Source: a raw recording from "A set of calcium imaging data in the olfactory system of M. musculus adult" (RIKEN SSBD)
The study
In vivo two-photon GCaMP imaging of the adult mouse olfactory system (sensory neuron cell bodies, their axon terminals in glomeruli, and mitral/tufted cells), comparing activity during nasal airflow and during odors at several dilutions.

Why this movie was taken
It is one recording of many in that collection, an odor trial in a living, tracheotomized mouse. It images mitral/tufted cells (dendrites in glomeruli, inferred) with GCaMP3, which brightens when calcium rises. Odor: valeraldehyde 1:100 (inferred from the label 'Var100'), for 12 s; onset near 55 s is inferred, not recorded. Artificial sniffing, one cycle per 0.6 s (inferred). Both panels show the same 390 x 24 µm strip, 0.66 µm per pixel. Top: gray fluorescence, fixed contrast, gamma 0.8, lightly smoothed. Bottom: dF/F against the mean of 48-53 s, 4 µm blur, detector offset not subtracted; black no change, red +30%, yellow +80%, white +150% or more, blue -25%, cyan -50%. 284 frames, 0.098 s apart, each the mean of 3 scans, covering 48.0-75.9 s of an 81 s recording. No motion or bleaching correction; small changes may be artifacts. No structures are labelled.

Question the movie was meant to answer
Does fluorescence along this strip change around the odor period, and if so where, when and in which direction?

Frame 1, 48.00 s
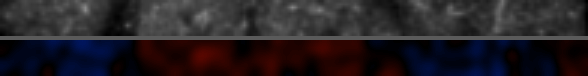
Mitral and tufted cells carry the olfactory bulb's output. Each typically sends one apical dendrite into a glomerulus, where its tuft receives glutamate from sensory axons that share a single odorant receptor, while periglomerular and short-axon cells adjust or suppress that input. The strip probably crosses several of these tufts: finely mottled, GCaMP3-filled neuropil is divided by dark gaps that could be vessels or glomerular borders, and a few brighter threads may be dendrites. Because the mouse breathes through a tracheal tube, a pump draws air through its nose, and in other work airflow alone can drive sensory neurons mechanically and pace the bulb. Valeraldehyde, expected near 55 s, will test which glomerular territories gain calcium through excitation, and which lose it as inhibition or reduced drive lowers ongoing activity.

Now, before odor, the tufts are at rest but probably not silent. Calcium signal in a central stretch roughly 150 µm long sits modestly above its own pre-odor mean, while much of the flanking neuropil lies slightly below. The steps partly follow the dark gaps, which suggests neighboring territories fluctuate separately, perhaps at different sniff phases. One frame cannot establish a rhythm, and slight tissue movement could produce similar small differences.

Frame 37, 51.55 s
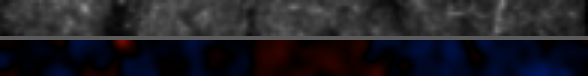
The tufts are still in their pre-odor state, but the fourth territory, beyond the last dark gap, is not merely wandering: its calcium rises and falls with a period close to 0.6 s. Crests near 48.3, 49.0, 49.5, 50.1, 50.8 and 51.35 s reach about 1-8% above baseline, troughs about 3-9% below, and neuropil and the bright, dendrite-like thread move together. The period matches the presumed artificial sniff, so each airflow pulse probably gives these tufts a small sensory input; in other work mitral and tufted cells lock to sniffing even without odor (PMC7378796). This frame catches the downstroke, with the fourth about 3% low.

The first territory carries a weaker ripple of similar timing. The second shows no clear rhythm and has slipped to baseline, while the third, roughly 85 µm wide beyond the narrow gap, is about 3% up, too little to interpret alone. The rhythm fades sharply at the last gap, as expected if glomeruli differ in sensitivity to airflow. The tissue barely shifts with the cycle, so sideways movement is an unlikely cause. The spot in the wide gap, where baseline is dim, is not convincing activity.

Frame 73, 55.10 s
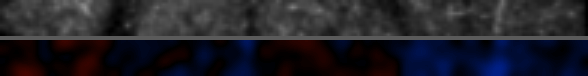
The tufts still show no odor response, and the fourth territory keeps following the presumed sniff. Its calcium crests every 0.6 s or so, at 51.94, 52.53, 53.13, 53.72, 54.41 and 54.90 s, while the level it rides on sinks: crests slip from about 9% above baseline to near zero, and the deepest trough, about 12% below, comes at 54.0 s. At 55.10 s it is in another trough, about 5% below. This dip is therefore the low phase of an airflow-paced rhythm on a slow downward drift, not odor-evoked inhibition. At 55.10 s valeraldehyde would have been on for about 0.1 s at most, probably too short for delivery, transduction and a visible GCaMP3 rise.

Weaker spontaneous or airflow-driven input could explain the slow sag. The thread dims with the neuropil while its shape and position stay the same, which makes sideways movement unlikely, although a small change in depth is not excluded. The first territory cycles weakly a few percent above baseline; the second and third stay within about 5% of it. Later decreases must exceed this sniff-paced swing to count as suppression.

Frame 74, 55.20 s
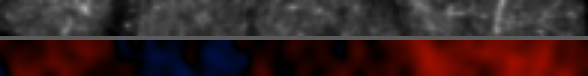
The tufts beyond the last dark gap have abruptly gained calcium signal, possibly the first sign of an odor response. In one 0.1 s step, this roughly 120 µm territory goes from about 5% below its baseline to about 14% above it, already higher than any of its airflow-paced crests before, which reached about 9%. The rise spans neuropil and the bright thread and begins close to the gap, as expected if tufts in one glomerulus share a burst of sensory input. The first territory is only about 7% up, within its earlier range, the third about 3%, and the second still slightly low, which argues against an excitation change along the whole strip.

Timing keeps the cause open. If valeraldehyde began at 55 s, about 0.2 s is a short but possible latency for delivery, transduction and a GCaMP3 rise; the inferred onset could also be slightly late. The rise starts from a trough, just when the next sniff-paced upstroke was due, so this is probably the first sniff that carries odor, though an unusually strong airflow burst could look the same for one frame. Persistence over the coming sniffs would favor odor-evoked excitation.

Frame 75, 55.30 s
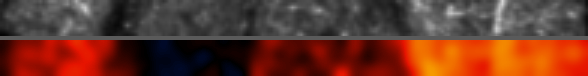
The tufts beyond the last dark gap are being driven harder, and this now looks like odor-evoked excitation. Their calcium signal climbs in 0.1 s from about 15-20% to roughly 45-60% above baseline, well beyond the pre-odor wandering. The rise now reaches the end of the strip, where it was weak before, and still stops sharply at the gap. Tufts there probably share a strong burst of sensory glutamate, perhaps amplified by external tufted cells, with GCaMP3 still catching up.

The first territory also rises, to about 25%, and the third more weakly and patchily, so my earlier view that excitation was confined to one territory held for only one frame. Valeraldehyde probably activates their receptors less strongly or later. The second stays near or slightly below baseline, but its dip was already there and is fading, so it is not evidence of evoked inhibition.

Graded steps at the gaps make a focus shift less likely. A strong airflow-driven burst remains possible until later sniffs are seen.

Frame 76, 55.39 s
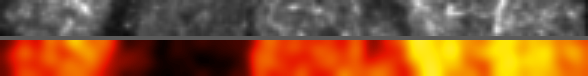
Excitation now spreads to tufts in three of the four territories. The third takes the largest step, from roughly 10% to 35-45% above baseline across nearly its whole width. The territory beyond the last gap made a similar jump one frame earlier and has now reached about 65-80%, so the third seems to lag it by roughly 0.1 s. Its receptor may be less sensitive to valeraldehyde, so its sensory axons take longer to recruit the tufts; GCaMP3's weak response to small calcium rises could exaggerate the delay. The first territory also climbs, unevenly, to about 35-55%.

The second territory has lost its dip and sits at or barely above baseline, ending sharply at the narrow gap. Its tufts probably receive little valeraldehyde-driven input, or local inhibition cancels it; the slight gain could be scattered light from its neighbors. This flat stretch between responding territories argues against strip-wide movement and supports separate glomeruli, but one rise still cannot separate odor from airflow.

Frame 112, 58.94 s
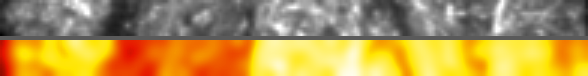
Tufts in all four territories are now excited, and three of them fire up anew with each presumed sniff. The first and fourth reach about 57 and 82% above baseline at 55.49 s, sag to 44 and 60% by about 55.7-55.8 s, then crest higher at 56.08 s; from there crests recur every 0.6 s through this sixth sniff. Calcium swings between roughly 50-55 and 80-90% in the first territory, 80 and 115-120% in the third, and 75 and 100-113% in the fourth. Each airflow pulse probably carries valeraldehyde to the sensory neurons, and GCaMP3 is fast enough here to show it; in other work every inhalation gives anesthetized tufts a distinct response (PMC3610170). Persistence and size far exceed the pre-odor rhythm.

The third overtakes the fourth at 55.59 s, climbing without a sag through the first sniff, so its brief lag did not mean a weak response. The second does respond, reaching about 28% at 55.99 s and 59% at 56.38 s, then 40-58%. Its smaller crests fall near its neighbors' troughs, so scattered light cannot explain them; its input may be late, or shaped by inhibition from those neighbors. Crests in the fourth ease from about 113 to 100%, perhaps through receptor adaptation. No territory falls below baseline.

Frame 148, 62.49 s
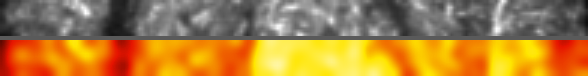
Tufts in the four territories adapt at different rates while each presumed sniff still drives them, although valeraldehyde should be flowing until about 67 s. Averaged over whole sniffs, the first loses the most, easing smoothly from about 68 to 50% above baseline; its crests fall from 84 to 66%, its troughs to about 39%, and its brightest processes hold up best. The fourth slides from about 87 to 74%, staying higher around the thread than at its far end. The third stays strongest: crests hold at 115-120% until 61.4 s and only then begin to fall, to about 110% at 62.0 s, so stronger excitation does not mean faster fading here.

The second does not fade: it fluctuates between about 44 and 66%, ending slightly above where it began, and its sniff rhythm becomes less regular. This argues against uniform bleaching or a general fall in odor delivery. Because pulses remain nearly as deep as before, each sniff still delivers fresh input, onto a lower level. Receptor adaptation is a likely contributor, since in other work prolonged odor weakens glomerular responses mainly at the sensory neurons (PMC4585128); presynaptic and periglomerular inhibition could each differ between glomeruli. Slow focus drift could contribute. None is below baseline.

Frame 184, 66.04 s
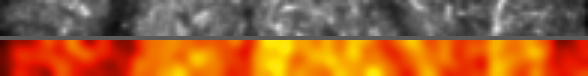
The tufts keep adapting before the expected odor offset near 67 s, and the third territory now loses the most calcium. Its sniff-averaged level falls steadily from about 89 to 65% above baseline, with crests going from 103 to about 79% and troughs from 79 to 52%, holding up best beside the narrow gap. Its fading was therefore delayed, rather than prevented, by strong excitation. The first territory loses little more, from about 50 to 44%, and is nearly level after 63.5 s. The fourth eases from about 74 to 65%, with the far end lowest.

All three still pulse at 0.6 s by roughly 25-35 percentage points, so the sensory drive is being trimmed, not withdrawn. The second slips only slightly, to just over 50%, without a clear rhythm, so the once wide gap between it and the third has narrowed. Sensory adaptation or presynaptic inhibition probably reduces the strongly driven inputs more, evening out output across glomeruli, but neither is imaged here. The uneven timing argues against bleaching alone; slow focus drift could still contribute. No territory has fallen below baseline.

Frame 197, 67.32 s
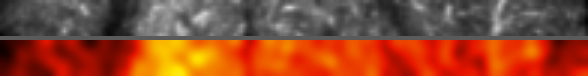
The tufts now appear to lose their odor drive, just after the expected 67 s offset. Until then they keep pulsing: calcium crests in the first territory at 66.24 and 66.83 s, near 55%, and in the fourth at 66.34 and 66.93 s, near 77%, with the third slightly ahead of the fourth each time. Those crests are hardly lower than the preceding ones, so adaptation had nearly stopped and did not cause what follows. The next rise does not come. Against 66.73 s, one sniff earlier, the first falls from about 48 to 18%, the third from about 72 to 42% and the fourth from about 54 to 32%, all below their preceding troughs. In the first and fourth the signal halves in about 0.3 s, so GCaMP3 and any lingering calcium clear quickly here.

The second does the opposite. It dips to about 43% while its neighbors crest, then climbs to about 60%. It may be released from lateral inhibition, or may simply crest later in each sniff; one rise cannot decide, and movement is not excluded.

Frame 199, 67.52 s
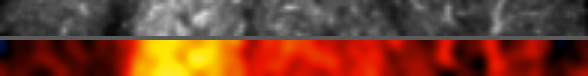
The tufts keep moving in opposite directions: three territories lose calcium while the second gains it. This supports loss of odor drive in the three, since no new pulse interrupts their fall. The fourth drops fastest, from about 32 to 14% above baseline in 0.2 s. Its thread and other process-like structures hold up best, while the neuropil between them and at its far end nears baseline. The third eases to about 30%, and the first to about 9%. Lingering signal may partly be GCaMP3's decay, and the fourth's patchiness could include a small focus shift.

The second climbs smoothly to about 70%, reaching 80% or more in its brighter part, above its levels in earlier notes, and its border at the narrow gap stays sharp. The climb has run for 0.7 s, longer than one sniff, so it is more than its usual late-sniff crest. Its tufts are probably still receiving excitation while inhibition from neighboring glomeruli relaxes, giving an off-type response; other imaging of mouse glomeruli finds that many become active after odor ends and suggests release from inhibition (PMC13066794). Late-arriving input remains possible. Tiny below-baseline spots near the strip's ends are too weak to call suppression.

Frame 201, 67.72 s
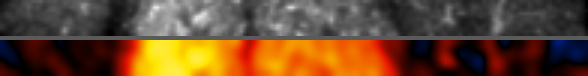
The tufts have split into two pairs: calcium in the third territory has turned upward and joined the second, while the first and fourth keep falling. The third climbs from about 31 to 52% above baseline across nearly its full width in 0.2 s, with most of the gain in the last 0.1 s. It had not simply lost its drive with the others; GCaMP3 decay cannot produce a new rise, so these tufts must be receiving fresh excitation or be released from inhibition.

The upturn starts about 1.0 s after the third's last rise began near 66.5 s, so it does not continue the odor-period timing. It falls where the faint ripple that this territory showed before odor, only 1-2%, would be rising. The airflow may therefore again set its timing, now acting on tufts left more excitable or still touched by odor; in other work different output neurons lock to different sniff phases without odor (PMC7378796). An off-type rebound remains possible on one rise.

The second gains only slightly, to about 75%, so its rise is slowing. The first nears baseline. In the fourth, patches between its processes slip below baseline, but no further than the pre-odor swing, so suppression is not shown.

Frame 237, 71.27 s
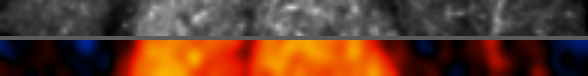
Tufts in the second and third territories stay excited for about six presumed sniffs after the likely odor offset, and the third is plainly paced by each of them. Its calcium swings every 0.6 s between about 40 and 62-68% above baseline, so repeated input, rather than slow GCaMP3 decay or a glomerulus sustaining itself, keeps it going. These crests come at a different point in the sniff from the odor-period ones and match its faint pre-odor ripple. That suggests ordinary airflow again sets the timing, while residual valeraldehyde, lingering receptor signaling or raised excitability makes each pulse larger.

The second peaks near 75% until 67.9 s, then relaxes to about 50-62%, and after 70.3 s to about 37-50%, pulsing less regularly. Its overshoot fits brief release from inhibition on top of prolonged drive. The first settles from a few percent above baseline to zero.

The fourth sinks to about 7% below baseline at 68.4 s, then recovers: crests climb from 8% at 68.7 s to 14% near 70.0 s and return to 9%, with troughs near zero. It pulses nearly opposite to the third, at its own pre-odor phase, so suppression remains unsupported. Its thread stays brightest, about 18% raised at 71.27 s, though a slight tissue shift could contribute.

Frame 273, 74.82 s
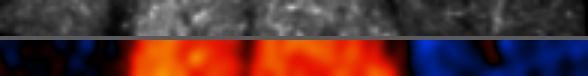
Tufts in the fourth territory now fall slightly below their pre-odor calcium level and stay there, while the second and third remain excited about 8 s after the likely odor offset. The fourth still follows the presumed sniff, but its whole cycle sinks: crests go from about 4% above baseline at 71.76 s to 7% below at 74.72 s, and troughs from about 3 to 14% below. The sniff-averaged level is about 6-10% below baseline from about 73 s, deepest near the last gap. A sustained drop outlasting several sniffs could reflect afterhyperpolarization, lateral inhibition or less ongoing input, but troughs near 12% below occurred before odor, so the lasting shift is the evidence and it is small. The first territory's stay near baseline argues against uniform bleaching; local focus drift remains possible, since the thread also fades to about baseline.

The third does not wane: it pulses between about 35 and 60% at each sniff, averaging about 48-50% throughout. The second averages about 34-42%, somewhat less than before. Its dip to 27% at 74.22 s and rise to 40% at 74.82 s are part of this sniff-paced swing, although its pulses stay less regular than the third's. Steady pulsing fits continued airflow-driven input better than signaling that is simply running down.

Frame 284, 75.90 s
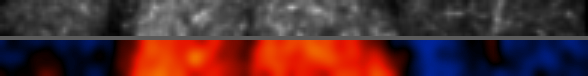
Tufts in the second and third territories are still excited about 9 s after the likely odor offset, and each presumed sniff keeps renewing their calcium. The third rises to about 61% above baseline at 75.01 s, falls to 33% by 75.41 s, climbs to 57% at 75.60 s and is back at 34% now. The second follows in step with smaller swings, between about 30 and 50%. Crests 0.6 s apart, continuing a rhythm unbroken since offset, show that these glomeruli are not simply sustaining themselves. The third's crests still fall at its faint pre-odor phase rather than its odor-period phase, so airflow probably paces tufts that remain more responsive; a trace of valeraldehyde could supply the extra drive.

The fourth stays about 7-15% below baseline and is deepest near the third's crests, but it has cycled at this phase since before odor, when the third was nearly quiet. Its own airflow timing therefore explains the opposition without new lateral inhibition, which remains only possible. Sideways tissue movement in each cycle is far too small to produce these swings. The first remains near baseline, so three territories end away from their pre-odor level, two clearly above it and one slightly below.

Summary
Mitral and tufted cells receive sensory input in glomeruli, each normally fed by axons sharing one odorant receptor, while local interneurons adjust that input. The strip probably crosses four glomerular territories. Before odor the fourth already pulsed with the presumed 0.6 s sniff, by about 5% either side of its mean; the first did so weakly and the third barely. The fourth's tufts then rose abruptly at 55.20 s, the first and third by 55.30 s, and the second over 55.4-56.4 s. Throughout the odor period the first, third and fourth pulsed with every sniff, the third highest, cresting near 120% above baseline, while the second swung less, around 50%. The first and fourth faded from the start, the third only after about 61.5 s. After the last odor-period crests near 66.9 s the first and fourth lost their drive within a second, while the second climbed to about 75% and the third resumed pulsing at a different sniff phase. Both stayed excited until 75.90 s, probably because airflow kept renewing their input. The first returned to baseline; the fourth settled about 6-11% below it from about 73 s.

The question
Yes, fluorescence changes around the odor period; the movie answers where, when and in which direction clearly, but the cause only partly. All four territories rise: three by 55.30 s, the second by 55.6 s, with excitation kept up to about 67 s. At 67.32-67.72 s the first and fourth fall while the second rises. At 75.90 s the second and third remain raised and the fourth is slightly below baseline. Sniff-averaged rises of about 50-100% with sharp territorial borders far exceed the pre-odor airflow rhythm, which serves as a control within the trial. The same onset order, with minor ties, and the same late second-territory peak recur in three other trials of this field. Odor timing is inferred, however, and a trial with clean air switched at the same moments is still needed to separate odor from a change in airflow.

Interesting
1. The second territory responds last and peaks after the likely offset, as its neighbors fall, in all four trials examined. Its tufts may be released from lateral inhibition, as proposed for off responses of other mouse glomeruli (PMC13066794), or late sensory drive may outlast the odor. I am confident of the timing, unsure of the mechanism. Imaging sensory terminals in the same glomeruli, with and without GABA receptor blockade, would help.

2. The third territory changes its place in the sniff cycle. It crests close to the fourth during odor, but after offset nearly opposite to it, at the phase of its faint pre-odor ripple. Two other trials show the same return with a stronger pre-odor ripple; in one more, the pre-odor phase does not match. My favored reading is airflow-paced input that odor temporarily overrides, with moderate confidence; residual odor could still enlarge the later pulses. Stopping or retiming airflow after offset, while measuring odor with a photoionization detector, would test it.

3. The fourth territory responds first yet ends slightly below baseline. Its opposition to the third after odor does not require lateral inhibition, because it keeps its own pre-odor sniff phase. Across the four trials its late level ranges from about 18% below baseline to no change, so confidence in true suppression is low. Repeated trials with a calcium-insensitive reference dye, then silencing interneurons, would separate inhibition from focus drift.

